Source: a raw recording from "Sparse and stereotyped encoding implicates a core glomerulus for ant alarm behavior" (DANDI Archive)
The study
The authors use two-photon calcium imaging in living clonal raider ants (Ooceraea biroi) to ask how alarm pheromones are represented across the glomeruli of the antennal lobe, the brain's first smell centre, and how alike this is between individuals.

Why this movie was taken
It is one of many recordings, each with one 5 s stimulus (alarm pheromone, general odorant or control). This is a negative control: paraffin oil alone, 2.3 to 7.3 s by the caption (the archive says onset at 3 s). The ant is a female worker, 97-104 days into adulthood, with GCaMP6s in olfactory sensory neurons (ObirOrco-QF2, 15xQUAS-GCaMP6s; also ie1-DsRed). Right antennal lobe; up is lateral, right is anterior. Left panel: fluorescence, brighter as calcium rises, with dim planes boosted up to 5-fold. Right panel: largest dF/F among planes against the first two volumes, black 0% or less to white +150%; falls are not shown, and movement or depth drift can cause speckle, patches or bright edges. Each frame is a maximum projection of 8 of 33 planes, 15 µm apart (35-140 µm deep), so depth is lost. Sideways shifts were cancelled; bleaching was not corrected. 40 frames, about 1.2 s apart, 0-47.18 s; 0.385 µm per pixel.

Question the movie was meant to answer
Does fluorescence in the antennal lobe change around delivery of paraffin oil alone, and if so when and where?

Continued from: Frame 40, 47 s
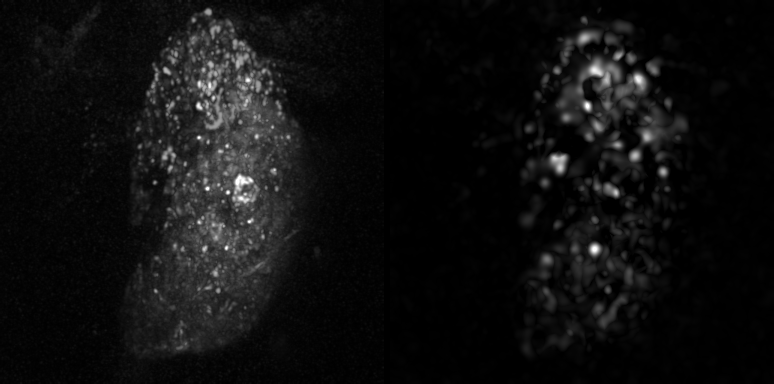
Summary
Olfactory sensory neurons carry spikes from the antenna into antennal-lobe glomeruli, where calcium entry at their terminals brightens GCaMP6s. Here most dF/F changes probably reported movement of the brain in depth rather than odour input. The layout was already changing between 0 and 1 s. By 2 s, around oil onset, small patches and arcs covered the dF/F map. The pattern partly reversed at 6 s, returned at 7 s, and collapsed by 10 s, shortly after delivery ended. It re-formed from 13 to 16 s without oil and lasted to 31 s. A brief excursion at 33 s replaced it, and it was largely restored by 35 s and then kept to the end with small fluctuations. Rapid switching between recurring layouts fits displacement better than GCaMP6s kinetics. Muscle contraction or haemolymph pumping is a likely cause, but neither was seen.

Beneath the movement, some calcium probably did change. A bright clump at the posterior edge, where a glomerulus answered alarm pheromone in another recording of this ant, lost about half its fluorescence, as leftover calcium would. A curved body rose before the oil and then faded, and a few small spots rose later.

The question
The movie answers this partly. Fluorescence does change around delivery, across most of the lobe and most strongly in its lateral half, but I see no clear glomerular response to paraffin oil. The change is under way before onset, and its structures shift shape and position. It reverses at 6 s with the oil still on and recurs at 15-16 s with it off; the 22 and 35 s frames show much the same lateral arcs and spots as 7 s. A similar pattern appears at 2-6 s in another recording of this ant, given 48% of an alarm pheromone, before three compact glomeruli respond from about 7 s for tens of seconds. With oil, those three sites show no such rise at 7-15 s. One small medial patch rose from 10 s and faded by about 22-28 s; spontaneous calcium, a delayed response or depth could each explain it. A weak response hidden by the movement cannot be excluded.

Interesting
1. Pheromone-sensitive glomeruli may keep calcium long after they are driven. The posterior-edge clump started at about 1.7 times the lobe average and fell steadily to about 0.9, through every change of depth, while the lobe as a whole lost less than a tenth. I am fairly confident that this is not displacement; that it is residue of an earlier odour is likely but unproven, because the order of the recordings is unknown and local bleaching could contribute. Checking the trial sequence, and imaging at longer intervals after a pheromone, would test it. If true, baselines in such trials would not be at rest.

2. The brain appears to move along one path between recurring positions: near baseline at 0 and 10-12 s, displaced at 16-31 s and after 35 s, and probably past baseline at 33 s. Sustained contraction of antennal, mouthpart or gut muscles could do this. I am fairly confident of the movement, but not of its cause. Filming the appendages, recording from muscles, or tracking a calcium-independent signal (DsRed, if it labels this tissue) would test it.

3. Small spots escape the shared pattern. The curved body brightened in place from 0 to 2 s and faded over tens of seconds, and a round anterior spot rose from 34 s, held, and faded after 44 s. Both fit spontaneous activity in a few axons, with moderate confidence. A compact medial spot at 45-47 s is less certain, because its site varies with depth. Depth-corrected imaging, before and after silencing the antennal nerve, would help.

